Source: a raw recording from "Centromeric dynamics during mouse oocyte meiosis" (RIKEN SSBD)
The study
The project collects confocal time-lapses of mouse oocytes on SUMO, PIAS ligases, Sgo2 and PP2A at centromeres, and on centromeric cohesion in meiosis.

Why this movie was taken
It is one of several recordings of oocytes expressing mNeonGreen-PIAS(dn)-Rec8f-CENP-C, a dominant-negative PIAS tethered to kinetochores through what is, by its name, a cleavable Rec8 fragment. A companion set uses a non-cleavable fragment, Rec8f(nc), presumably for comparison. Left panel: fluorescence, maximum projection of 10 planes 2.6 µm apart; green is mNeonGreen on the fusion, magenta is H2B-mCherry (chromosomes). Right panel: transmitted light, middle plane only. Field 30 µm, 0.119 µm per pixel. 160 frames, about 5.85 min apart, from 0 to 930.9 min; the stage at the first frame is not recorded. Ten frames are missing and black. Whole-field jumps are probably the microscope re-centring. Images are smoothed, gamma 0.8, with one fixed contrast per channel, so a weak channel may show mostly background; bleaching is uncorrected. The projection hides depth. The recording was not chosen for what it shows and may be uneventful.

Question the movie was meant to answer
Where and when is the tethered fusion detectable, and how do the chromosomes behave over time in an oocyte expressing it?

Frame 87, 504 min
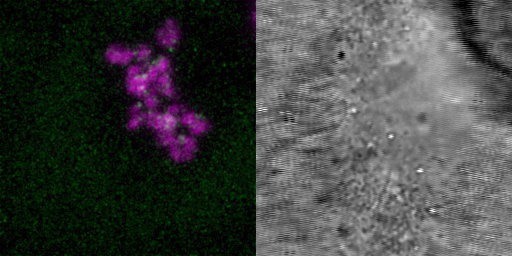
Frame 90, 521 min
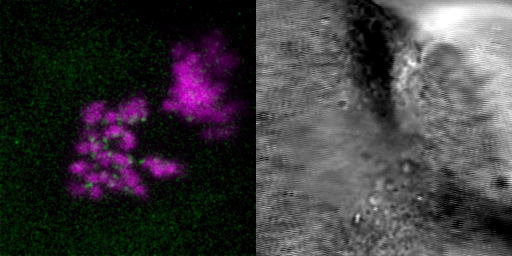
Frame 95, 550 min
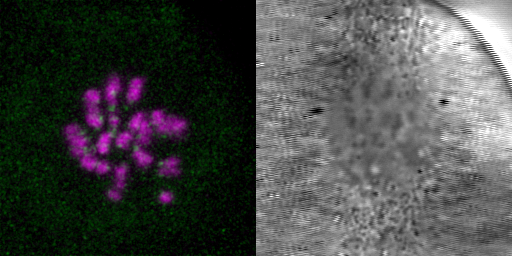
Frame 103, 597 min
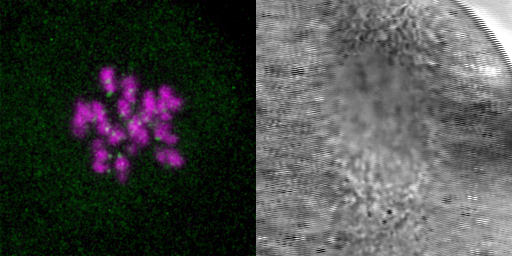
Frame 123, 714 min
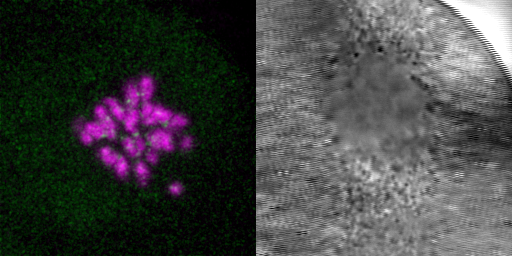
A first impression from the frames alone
Small bodies with less than a dyad's H2B signal leave the MII array: possibly single chromatids. Frames show: from about 544 to 773 min small bodies, roughly 1.5-2 µm across, stand clear of the array. The isolated ones often carry about 0.2-0.5 of the average H2B-mCherry signal per dyad. At least one has an mNeonGreen focus, so it is centromere-bearing. About 22 bodies were distinguishable at 855 min, against 20 dyads expected. Established: centromeric cohesin should hold sisters together until anaphase II. Inference: one or a few dyads may have lost centromeric cohesion early while most stayed intact, possibly because a dominant-negative PIAS at kinetochores affects the Sgo2-PP2A system. The smallest dyads, depth dimming or tilt could mimic this. Among companion oocytes, one with the cleavable fusion lacked comparable strays and one with the non-cleavable fusion had several, so cause is not assigned.

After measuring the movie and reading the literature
Half-sized chromosome bodies stray in one egg
In one mouse egg carrying a SUMO-ligase blocker on a cleavable chromosome tether, a few bodies with about half a chromosome's DNA signal leave the second-division array and later rejoin it, probably because one or two chromosomes had already split into their two sister halves.

The deciding tests could not be run: no stray was resolved to one kinetochore, there is no z-stack for true H2B content, and no dyad was seen to split. What follows is therefore inference from one oocyte.

After meiosis I an egg should hold 20 dyads, each two sister chromatids joined at the centromere. In this oocyte small H2B-positive bodies leave the MII array between about 544 and 773 min and later rejoin it. They are real: in-focus isolated bodies have a median of 0.48 of the mean dyad signal, and 34 of 66 detections fall below 0.5. At the same stage two cleavable companions give medians of 1.03 and 1.12 and 0 of 36 and 0 of 5 below 0.5. These are repeated views of few bodies.

Projection could mimic this if a body lay out of focus. Area at each body's own half-maximum, which dimming should not reduce, is 1.32 µm2 for small and 2.76 µm2 for full-signal bodies. Requiring small signal and small area, two or more appear together in 9 of 31 main frames and in no L36 or L43 frame. Against this, the strictest focus gate leaves almost no frame with two, and frame 112, which seemed to show four, has only two that pass.

The smallest complete dyad, chromosome 19, should measure 0.47 and may be one of the strays. It cannot be two, and frames 124 and 125 each show two near 0.45. Yet with 10-15% measurement error a complete set gives two below 0.62 in 25-50% of simulated frames and three in 2-11%. The late array also has extra small objects compared with L36, whose sizes follow the karyotype, but L43 lies between them. I put premature separation of one or two dyads at about 0.65.

Cause is untested. Half-signal strays occur in 1 of 3 evaluable cleavable and 1 of 2 non-cleavable oocytes (L15 equivocal), there is no fusion-free oocyte, and retained green foci are no stronger here than in stray-free cleavable oocytes. Young control eggs show 8% premature separation in one study.

The behaviour is known: in PMC9858517, partial Rec8 loss yields a few chromatids that wander and realign. A need for PIAS in keeping cohesin after anaphase I is credited to Ding et al. 2018, known here only through PMC12436617. Little is new beyond this single example. Original z-stacks or MII spreads would decide it.

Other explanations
1. Smallest complete dyads: chromosome 19 (expected 0.47), sometimes with an under-measured chromosome 18 (0.69). Explains one recurring stray fully, and two at once with error. Against: 9 of 31 frames show two or more small by signal and size, L36 0 of 22 and L43 0 of 5; five objects near or below 0.55 in the late main array, one in L36. About 0.2.

2. Depth dimming or end-on tilt. Real for dim detections (frames 102, 128, 129) and perhaps for some members of the groups, since strict focus gating removes nearly all frames with two. Against: dimming alone should not halve the own-half-maximum area, and end-on dyads in L36 are small in area but keep near-full signal. About 0.1.

3. Chromosome fragments. Some strays carry a green focus but most detections show none, so acentric pieces are not excluded. About 0.03.

4. An extra chromosome from a meiosis I error; an outlying homologue is visible at frame 68. It would add one body, not several half-signal ones. About 0.02.

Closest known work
Nearest opened: PMC9858517, mouse MII eggs with partial Rec8 degradation; a few single chromatids scatter and about 62% of misaligned ones return to the equator within 3 h. Same: live H2B, a few bodies leaving and rejoining. Differs: Rec8 Trim-Away in eggs already at MII.

PMC12618256 (opened): graded REC8 loss in meiosis I gives about 0-8 separated chromatids per MII egg. Differs: direct REC8 loss, not PIAS.

PMC8629431 (opened): one or two univalents become single chromatids at meiosis I in Mlh1-/- oocytes. Differs: genetic cause.

PMC5454377 (opened): premature separation in 8% of young and 63% of old MII eggs, fixed spreads; a background rate.

PMC12436617 (opened): single chromatids when separase stays active after anaphase I; cites Ding 2018.

PMC4507009 (abstract only): univalents precede age-related meiosis I errors.

Left as new: only that it may happen in one oocyte with the cleavable PIAS(dn) tether; not established as an effect of that tether.

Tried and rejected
Retained green foci as the reason this oocyte differs: no excess. Foci per stray as a one-versus-two-sister test: too weak, since full-signal bodies average only 1.3 foci here and 0.8 in L36. Watershed count alone: main 19-27 depending on settings. My earlier statement that about four chromatids were shown at once is withdrawn: four do not pass the size test in any frame. My earlier statement that L15 had none is changed to equivocal. One contact-sheet call failed part-way on a black frame and was redone.

